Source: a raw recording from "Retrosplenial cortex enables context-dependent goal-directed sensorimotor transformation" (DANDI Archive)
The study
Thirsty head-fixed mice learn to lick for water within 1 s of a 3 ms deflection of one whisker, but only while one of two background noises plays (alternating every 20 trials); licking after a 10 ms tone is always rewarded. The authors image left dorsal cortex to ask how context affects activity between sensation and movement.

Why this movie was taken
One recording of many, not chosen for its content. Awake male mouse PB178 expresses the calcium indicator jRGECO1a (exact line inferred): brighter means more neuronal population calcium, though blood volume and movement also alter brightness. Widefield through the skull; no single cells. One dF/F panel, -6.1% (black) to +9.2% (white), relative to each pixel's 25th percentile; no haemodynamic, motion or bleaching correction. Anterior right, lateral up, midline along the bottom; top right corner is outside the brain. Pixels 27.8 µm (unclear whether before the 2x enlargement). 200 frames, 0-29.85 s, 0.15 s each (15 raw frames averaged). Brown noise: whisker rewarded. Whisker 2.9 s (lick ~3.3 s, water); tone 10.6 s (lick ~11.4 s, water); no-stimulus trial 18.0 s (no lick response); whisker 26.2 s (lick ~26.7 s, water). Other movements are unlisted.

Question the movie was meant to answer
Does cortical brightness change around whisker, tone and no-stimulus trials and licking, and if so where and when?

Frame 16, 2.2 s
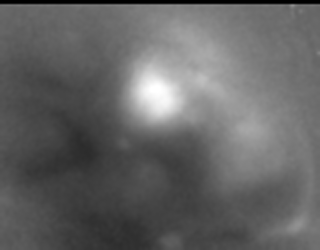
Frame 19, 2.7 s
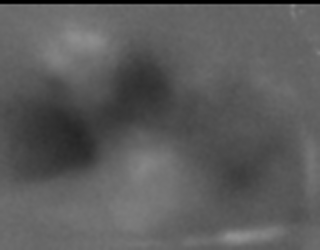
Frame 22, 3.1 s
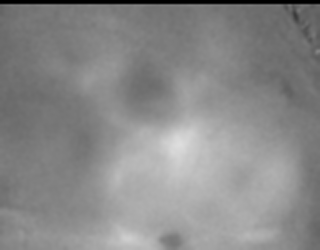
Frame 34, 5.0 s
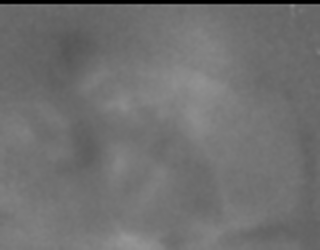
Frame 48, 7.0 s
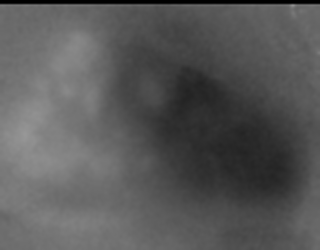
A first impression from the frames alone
A population that bursts strongly without cues is left as a hole in the activity of rewarded trials. Seen: this site gives one of the strongest uncued bursts (2.2 s), yet at 3.1-3.3 s a disc at nearly the same place stays near reference while surrounding cortex surges; similar but less sharp, slightly more posterior gaps appear at 11.8 and 27.2 s. Inference: task engagement or licking may suppress this module by surround inhibition, or it may represent a face part that is still during licking. After the 2.2 s burst the first gap may simply be refractory, but the later gaps do not follow so close a burst.

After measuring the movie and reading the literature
Cortex "hole" begins before the rewarded trial
A patch of mouse face cortex that flashes on its own does look like a dark hole early in one rewarded trial, but the hole starts before the stimulus, just after the patch's own flash; similar holes appear without licking, and in another rewarded trial the patch brightens almost as much as its surroundings.

What cannot be settled comes first: there is no blood correction or face video, only one trial shows a true disc, and the cause of that disc is untested.

The first reader saw a site in central-lateral cortex that flashes without a cue at 2.2 s and then appears as a dark hole when the rest of cortex surges in a rewarded whisker trial. The proposal was that engagement or licking silences this module.

The flash and the hole are real and overlap in one of three hits. The flash is centred at (157,93) and is about 41 pixels across; the disc at 3.0-3.15 s is similar in width and darker than its surroundings on every side. A calcium-insensitive animal shows far smaller differences at these pixels, though it did not lick.

The timing changes the meaning. The disc is dark at 2.70-2.85 s, after the flash and starting before the whisker moves. During the trial the site brightens from about -2.8% to +2.6%; it lags because it started low. Apart from this flash, five of seven others in the clip were followed by a local trough. But this is not a general law: two of three in the same mouse's other clip, without significance, and none of eight at the strongest sites of the other three calcium clips. Four of nine dark episodes at the site had no preceding flash, and seven of nine had no recorded lick. A crisp disc appears in a no-stimulus trial without a lick response. So the hole is not a signature of reward or licking, and whether the flash caused it remains open.

The later gaps do not rescue the idea. In the tone trial the site averages 4.4% against 4.7% around it. In both later hits it sits on a slope: darker than the lick-active cortex in front and medially, brighter than the cortex behind. The gap centre lies about 35 pixels away. The third hit is modestly low and no close flash clearly explains it; this is the best remaining evidence for the original idea. A broader gap nearer whisker cortex is negative in 12 of 13 licking events from three mice, though clearly outside quiet variation in only about half, and usually it is a smaller rise, not a fall. I infer that licking drives other areas more than whisker cortex.

In the passages I read, the source paper concentrates on the first 120 ms after stimuli and does not discuss these features. Local activation and deactivation in quiet wakefulness are well described; stimulus-locked suppression of orofacial cortex is related but different. What is left is a modest hypothesis from one trial: recent spontaneous activity may locally blunt the start of a task response.

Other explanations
RIVAL 1: quiet-state dynamics. Local bright and dark patches come and go when the mouse is not licking, and the disc is one of them. For: 7 of 9 negative episodes have no recorded lick and 4 of 9 no preceding burst; frame-to-frame SD of the site difference falls from 1.49 to 0.44 in licking here and 0.68 to 0.39 in the same mouse's other clip. Against: no consistent fall at these pixels in the other three movies (0.43 to 0.51, 0.51 to 0.48, 0.35 to 0.71). About 60% as a contributor; overlaps with (a).
RIVAL 2: haemodynamic dip after the burst. Excitation is 563 nm, where haemoglobin absorbs (established knowledge). For: darkness lasts over 1 s after frame 16. Against: already strong at 0.45 s. About 20% as main cause; untested.
RIVAL 3: task or licking inhibits the module. For: site minus ring is negative in 3 of 3 hits, two at the low tail. A burst does not clearly explain the third: the 2.44 burst was 1.0 s before the stimulus, outside the tested trough window, and the nearer rise (+1.08, frame 175) is small and its 0.15 s bin can include the stimulus. Against: tone hit, 0 of 2 unrewarded lick events, deeper no-lick episodes, above-median absolute signal in 5 of 5. About 6%.
RIVAL 4: a face part that is still during licking. No face video; about 15%.
RIVAL 5: bleaching, motion, display or excerpting. The 15-frame (0.15 s) averaging and 0.8 px smoothing cannot make a disc about 40 px wide lasting several frames, but blur onset order within 0.15 s; median reference keeps the sign. Single 30 s excerpts can make one burst-trial coincidence look like a rule: that is likely what happened to the original title. Under 5% for the disc itself.

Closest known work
NEAREST, opened: PMC6331430 (passages; Cortical States of Wakefulness): large slow fluctuations in quiet wakefulness, smaller and faster when active, and local activation/deactivation especially in quiet wakefulness. Same: local bright and dark episodes in quiet, smaller swings at this site in licking. Differs: membrane potential/LFP. Left as new: only that one such dark episode, after a burst, carried into a hit and looked like a task-related hole in wide-field images.
PMC8285666 (passages opened; Esmaeili 2021): wide-field whisker task, transient suppression of tjS1/tjM1 in hits before delayed licking. Same: lab, preparation, local reduction near hits. Differs: stimulus-locked and tied to withholding licking; here the disc precedes the stimulus and the mouse licks at once.
PMC6859494 (passages opened; Mayrhofer 2019): wS1 carries the whisker stimulus, tjM1 encodes licking. Same: separates whisker from licking cortex. Differs: no burst-linked hole.
PMC3389675 (listed by search, not opened): surround suppression in barrel cortex, possible mechanism only.
PMC9876570 (listed by search, not opened): neocortical deactivation around awake ripples; a lead only.

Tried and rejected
Engagement suppression: rejected on the tone hit, unrewarded licking and no-lick episodes. 'Strong uncued site equals lick gap' as a rule: spatial correlation of lick-time and quiet-burst maps is -0.13 in the main movie but +0.39, +0.50, +0.55, +0.41 elsewhere. After-trough as a general property: 0 of 8 bursts in the other three calcium movies; a whole-field census gave undershoot after 44% of peaks in the main movie and 12, 6, 6 and 18% in the others. Amplitude-dependent trough: not established. My earlier statement that all reported p values ignore autocorrelation was addressed with circular shifts. My earlier statement that the third hit is explained by a burst is withdrawn: that burst lies outside the tested window. Licking windows were set by me from event times and the sustained rise, not lick logs.

